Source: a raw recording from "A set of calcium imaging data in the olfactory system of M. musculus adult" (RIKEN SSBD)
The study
The collection uses in vivo two-photon GCaMP imaging of adult mouse sensory neurons, their axon terminals in glomeruli, and mitral/tufted cells, to compare activity during nasal airflow (natural breathing, artificial sniffing or continuous flow) and during odors at several dilutions.

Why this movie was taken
It is one odor trial of many. The mouse is alive and tracheotomized, with artificial sniffing (one cycle per 0.6 s, inferred). GCaMP3 reports calcium in mitral/tufted cells, inferred to be dendrites in glomeruli. The odor is benzaldehyde 1:100 (inferred from the label) for 12 s; onset, about 55 s, is inferred from signals in sampled trials, not recorded. Both panels show the same 211 x 32 µm strip. Top: gray fluorescence, lightly smoothed. Bottom: dF/F against 48-53 s, blurred by 4 µm: black no change, red +30%, yellow +80%, white +150% or more, blue -25%, cyan -50%. Frames are 0.103 s apart, each the mean of 3 scans, covering 48.0-75.9 s of 81 s. Motion and bleaching are uncorrected; detector offset is not subtracted.

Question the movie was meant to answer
Does mitral/tufted calcium change around the odor exposure, and if so where, when and in which direction, and does any signal follow the sniff cycle?

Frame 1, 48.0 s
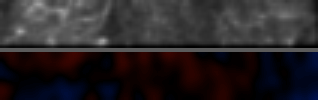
Mitral and tufted cells, the output neurons of the olfactory bulb, gather sensory input here. Each typically sends one apical dendrite into a glomerulus, where it branches into a tuft and receives glutamate from the axons of sensory neurons sharing one odorant receptor. Periglomerular and short-axon interneurons shape that input, so an odor can excite some glomerular tufts and suppress others. GCaMP3 reports the resulting dendritic calcium, from synaptic input and back-propagating spikes, but too slowly to resolve single spikes. Nasal airflow itself can also drive sensory neurons, so artificial sniffing may impose a 0.6 s rhythm before benzaldehyde arrives.

The neurons are now in their pre-odor state. Fine bright processes form a tangled mesh at one end of the strip, bounded by a curved process and a darker gap; a dimmer middle region and another textured zone follow. These are probably dendritic tufts of two or more glomeruli, though the borders are uncertain. The few bright spots could be thicker dendrites cut in cross-section. Calcium sits near baseline, with only weak, patchy departures of both signs that ignore these territories. This frame lies within the reference period, so noise or slight motion could explain them, and one frame cannot reveal sniff coupling.

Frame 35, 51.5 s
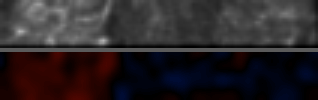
The mesh glomerulus is already following a rhythm at the sniff period, before the inferred odor onset. Its mitral/tufted dendrites rise and fall together by about 7% either side of their mean, peaking at 48.5, 49.1, 49.7, 50.4, 51.0 and about 51.6 s, one swing per 0.6 s. The change fills the tuft and ends at the curved process and dark gap, which supports the mesh as one glomerulus whose dendrites share input. The dimmer middle and far territories show no such rhythm.

Airflow timing was not recorded, but the regularity makes it likely that each artificial sniff drives this glomerulus's sensory neurons, mechanically or through residual odor, and that they excite the tuft. In anesthetized mice, sensory terminals in most glomeruli and about two-thirds of tufted cells, but fewer mitral cells, lock to sniffing without added odor (PMC7378796). Tufted dendrites may therefore contribute strongly here. Movement is an unlikely cause, because the processes hold their positions and neighbouring neuropil does not oscillate.

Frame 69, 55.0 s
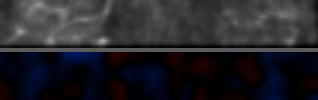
The mesh glomerulus keeps its steady rhythm, so its output dendrites are still being driven once per sniff period rather than held active. Calcium peaks at 52.2, 52.7, 53.3, 53.9 and 54.6 s, about 4-8% above reference, and falls 6-8% below it between peaks. The whole tuft moves together, while the middle and far territories stay patchy and near zero, which argues against a field-wide brightness change.

The peaks stay on the same 0.6 s schedule as before, which favours pacing by the artificial sniff over free-running bursts of external tufted cells. Those cells burst spontaneously and synchronously within a glomerulus in slices, so here they more probably amplify each volley of sensory input than set its timing. The troughs lie below zero simply because the reference averages whole cycles; calcium clearing between sniffs can explain them without inhibition.

No territory shows a clear benzaldehyde response by 55.0 s, around the inferred onset.

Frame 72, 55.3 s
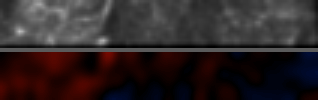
The mesh glomerulus takes its next sniff-paced volley. Its mitral/tufted dendrites go from slightly below baseline at 55.0 s to about 9% above it 0.1 s later, peak near 11% at 55.2 s, and are already fading at 55.3 s. The peak arrives 0.6 s after the previous one, at 54.6 s, and is only slightly larger than the 4-10% peaks before it, so this is a beat of the ongoing rhythm rather than a separate event. No spread across the tuft is resolved, so the dendrites are probably driven together by a volley of sensory input, amplified by external tufted cells and glutamate shared within the glomerulus.

The curved process rises with the mesh, so it may be a dendrite of this glomerulus rather than only its border, though slight motion could brighten such a sharp edge. Beyond it, the other territories show only faint, mixed changes.

The beat falls near the inferred benzaldehyde onset, but it keeps the pre-odor schedule and cannot be called an odor response.

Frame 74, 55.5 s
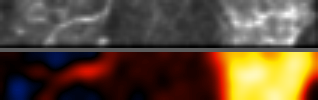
The glomerulus in the far textured zone now responds strongly, most likely to benzaldehyde. Its mitral/tufted dendrites go from near baseline at 55.3 s to roughly 10-20% above it at 55.4 s, then to about 80-120% at 55.5 s, far beyond any earlier fluctuation. The whole tuft rises together and stops at sharp borders, as expected if sensory neurons sharing one receptor release glutamate throughout it and recurrent excitation within the glomerulus amplifies the input. Because odor onset was inferred from such signals, its latency cannot be measured.

The mesh glomerulus does not join in; its latest sniff-paced beat is over and parts dip slightly, as they did between beats before the odor.

One thin process crossing the mesh does brighten, by about 25-35% after blurring and some 60% along the process itself. It meets the upper end of the curved border process, but the border process otherwise goes on fading from its last beat. The crossing process is therefore probably a single dendrite with its own drive, perhaps from a cell serving another glomerulus, though that link is unseen.

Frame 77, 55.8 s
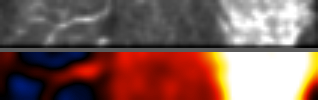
A second territory joins the odor response: the mitral/tufted dendrites of the dim middle region, only about 5-12% above baseline until 55.7 s, step up to roughly 20-25% by 55.8 s. Light scattered from the far glomerulus should fade with distance and follow its time course. This rise instead reaches the dark gap almost undiminished, and jumps after the far glomerulus has already passed 150%. The middle region is therefore probably a separate glomerulus, or neuropil spanning more than one, whose receptors bind benzaldehyde more weakly and so drive its output cells later. Out-of-focus dendrites could contribute.

The far glomerulus climbs above 150% across most of its tuft by 55.6 s, so the dF/F scale hides its later course.

The mesh tuft misses its beat. Outside its crossing dendrite it stays near zero, with parts about 5-7% below, at the moment its next 0.6 s peak was due. The odor has thus probably cut the sniff-paced input to this glomerulus or its effect, through inhibition, receptor-level antagonism or weaker sensory release. One missing beat is thin evidence by itself.

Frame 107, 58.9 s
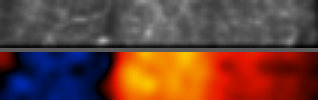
The two benzaldehyde-driven glomeruli now part ways, although the 12 s odor should still be present. Raw fluorescence of the far tuft reaches at least fourfold baseline near 56.0 s. After 56.8 s its excess falls, halving about every half second by 57.5 s, to 15-30% by 58.9 s. So steep a fall, near GCaMP3's own decay, suggests that its drive has largely collapsed. Sensory adaptation, depolarization block, transmitter depression or GABAergic feedback could cause this.

The middle glomerulus instead climbs in sniff-sized steps, with peaks of about 54% at 56.0 s and 88% at 56.6 and 57.1 s. It then swings between roughly 45 and 65% every 0.6 s, so each artificial sniff probably delivers a fresh pulse of odor-driven input.

The mesh tuft sinks to about 10% below baseline and nearly loses its own rhythm. Lateral inhibition could do this, but in other mice suppression of mitral/tufted calcium usually accompanied reduced glutamate input, with little evidence for lateral inhibition (PMC8059884). Its crossing dendrite follows the far glomerulus's time course, which hints at shared drive.

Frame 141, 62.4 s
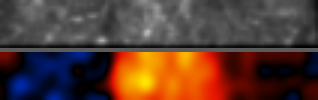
The middle glomerulus now carries the odor response alone, and it does so sniff by sniff. Its mitral/tufted dendrites peak at about 61-69% and fall to 42-49% every 0.60 s, from 59.0 to 62.0 s. The swing covers the whole territory and is largest around one bright process, probably a thick dendrite. Its peaks trail the mesh's fainter beats by about 0.15 s. Odor drawn in with each sniff probably reaches its sensory neurons as a fresh pulse, on top of a steady drive that keeps calcium from clearing.

The far glomerulus has fallen silent although benzaldehyde should be present until about 67 s: its tuft drops from 15-30% to within roughly 10% of baseline by 60.0 s. Dendrites held depolarized would probably keep admitting calcium, so this favours lost input over block in the dendrites themselves. In anesthetized mice, habituation after prolonged odor arose mainly in the sensory neurons (PMC4585128).

The mesh tuft remains 6-14% below baseline and keeps only about a third of its pre-odor rhythm, at an unchanged schedule. Because this outlasts the far response, that neighbour cannot be its only cause. Steady bleaching would not flatten the rhythm.

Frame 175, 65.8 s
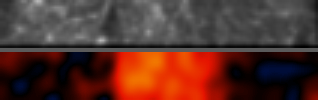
The middle glomerulus is still driven by each sniff, and its response only slowly weakens before benzaldehyde's inferred end near 67 s. Its mitral/tufted dendrites peak at about 75% at 63.2 s, then at 72, 71, 64 and 68% by 65.5 s, with troughs sliding from 54% to 41%. Averaged over a sniff, the decline is small, from roughly 63 to 55%. The beat itself stays nearly as large, so every sniff still delivers a pulse of input. Gradual sensory adaptation or transmitter depression could explain the sag.

The far tuft drifts from about 6% to baseline, so its silence during the odor persists.

The mesh tuft climbs back to its baseline while odor should still be flowing, and its 0.6 s rhythm strengthens with it: peaks grow from about 2% to 8%, and troughs ease from -10% to near zero. Level and beat recovering together suggest that sniff-paced input is returning to this glomerulus. Recovery starts while the middle glomerulus is at its strongest, so inhibition from that neighbour is not a sufficient explanation; fading inhibition from elsewhere or adaptation in the suppressed pathway is possible.

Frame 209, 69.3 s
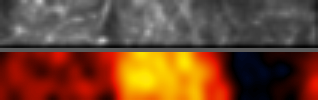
The middle glomerulus surges as benzaldehyde should be ending, which looks like an off-response. Its sniff-paced peaks shrink to about 56% at 66.2 s and 48% at 66.8 s. From 67.1 s its mitral/tufted dendrites then climb for 0.6 s without a trough, from about 37% to 84% at 67.7 s, and ease to near 70%. The surge comes 12 s after the far glomerulus first responded, matching the exposure. Its sniff swing shrinks within two cycles, so input is no longer arriving as pulses. A strong rebound argues against transmitter depletion as the whole cause of the preceding sag; odor removal probably lifted inhibition or released sensory neurons from block.

The mesh tuft keeps its small beats, with troughs of -7 to -8% at 66.9 and 67.5 s, then beats on a raised level: peaks of about 16, 32 and 29% at 67.8, 68.4 and 69.0 s. Its rise starts about 0.4 s after the middle one's. Dendrites at the extreme far end reach about 45% at 67.6 s and repeat at 0.6 s intervals as they decline.

The far tuft stays near baseline, which argues against easily reversible block there.

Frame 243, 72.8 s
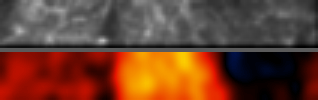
The middle glomerulus keeps responding more than 5 s after benzaldehyde's inferred end, but no longer in time with the sniff. Its mitral/tufted dendrites hold at about 62-73%, with a brief dip to 52% at 72.7 s, and no 0.6 s swing rises above noise. This level lies below its own odor-phase peaks, so the display and probably the indicator could have shown a rhythm. Input must be continuing in a steady form, from persistently firing sensory neurons, odor held in the nasal mucus or recurrent activity within the glomerulus.

The mesh tuft does the opposite and beats once every 0.6 s on a raised level, between troughs of about 9-18% and peaks of 27-38%. The beat, about 9% either side of its mean, is larger than before odor and keeps the same schedule. Sniff-paced input has therefore returned and strengthened, and airflow evidently continues. The middle glomerulus's loss of rhythm is thus its own.

The far tuft sits within about 2% of baseline, so it shows neither rebound nor a clear depression. Dendrites at the extreme far end fade to about 10-15%.

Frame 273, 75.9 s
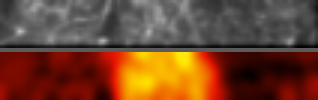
The middle glomerulus holds a plateau about 6-9 s after benzaldehyde's inferred end. Its mitral/tufted dendrites recover from the brief dip to about 70% by 73.4 s, then stay near 58-70% with no net fall and no sniff rhythm. A decay this slow means steady drive continues: smoothly clearing odor alone should bring a decline, so persistent sensory-neuron firing or recurrent excitation within the glomerulus is probably involved.

The mesh tuft continues its sniff-paced beats, with peaks of about 36% at 73.1 s, 28% at 73.7 s, 36% at 74.4 s and 32-35% at 75.0 and 75.6 s, falling to 12-18% between them. It ends near a trough, at 13%. The middle glomerulus does not share these beats, so the two are not simply driven together.

The far tuft, near zero until 74.5 s, edges up to about 5% at 75.3 s and 6% at 75.9 s. The two small rises are one sniff apart, so input to this glomerulus may be starting to recover from adaptation or inhibition, though in this trial they barely exceed noise.

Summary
Mitral and tufted cells, the bulb's output neurons, extend dendritic tufts into glomeruli. There, sensory axons excite them and interneurons shape the response. GCaMP3 shows three probable glomerular territories behaving differently on one benzaldehyde trial. Before the odor, the mesh tuft rose and fell by about 7% every 0.60 s. The far tuft then rose from near baseline at 55.3 s to above 150% by 55.6 s, collapsed after 56.8 s, and was within 10% of baseline by 60.0 s, although odor should have lasted until about 67 s. The middle territory joined by 55.8 s and swung between roughly 40 and 75% once per sniff period. Meanwhile the mesh dipped about 10% and nearly lost its rhythm, recovering gradually after about 62 s. Near the inferred odor end, the middle territory jumped to 84% at 67.7 s, lost its rhythm and stayed near 65% until 75.9 s. The mesh then beat more strongly on a raised level, with peaks of about 27-38%. Adaptation, inhibition and recurrent excitation probably shape these differences, but the movie cannot separate them.

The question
The movie largely answers this. Calcium clearly changes around the odor: the far tuft rises strongly and transiently (55.4-59 s), and the middle territory rises and stays raised (55.8-75.9 s), with a further jump at 67.1-67.7 s. The mesh decreases weakly (about 56-62 s) and is raised after the odor (67.8-75.9 s). Three repeat trials of the same field show the same sequence, including the mesh decrease, so chance drift is an unlikely cause, although motion and bleaching are uncorrected. A signal does follow the sniff period, and it moves between territories: the mesh before odor (about 7% either side of its mean), mainly the middle territory during odor (about 10%, some 0.15 s later in the cycle), and the mesh again afterwards (about 9%). The mesh schedule stays constant throughout. Recorded airflow would be needed to name the sniff phase. Latency cannot be measured, since odor onset was inferred from these signals, and without blank trials odor specificity is unproven.

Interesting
1. The far glomerulus silences itself during odor and shows no clear rebound for about 7 s. This could be sensory adaptation, depolarization block or presynaptic inhibition of sensory terminals. In anesthetized mice, habituation to prolonged odor arose mainly in the sensory neurons (PMC4585128), which favours adaptation. I am confident of the collapse, not its cause. Imaging sensory terminals across dilutions, then blocking GABA-B receptors, would help separate these: lower concentration should prolong a response cut short by block.

2. The middle glomerulus switches from a pulsed response during odor to a steady one after it. The switch comes with a surge about 12 s after the far glomerulus's onset, in this trial and three repeats, so its link to offset is well supported. Released inhibition, sensory neurons recovering from block, or persistent recurrent firing could explain it. Varying odor duration with recorded valve timing, and imaging sensory terminals, would test it.

3. The mesh glomerulus beats at the sniff period before odor, loses most of its beat and level during it, then beats more strongly afterwards. The rhythm is clear; its mechanical origin is likely but unproven. The loss could reflect reduced sensory input, as in mice where suppressed mitral/tufted calcium usually accompanied reduced glutamate (PMC8059884), or lateral inhibition. Pausing airflow would test the rhythm; imaging glutamate release and local GABA-receptor block would test the suppression.

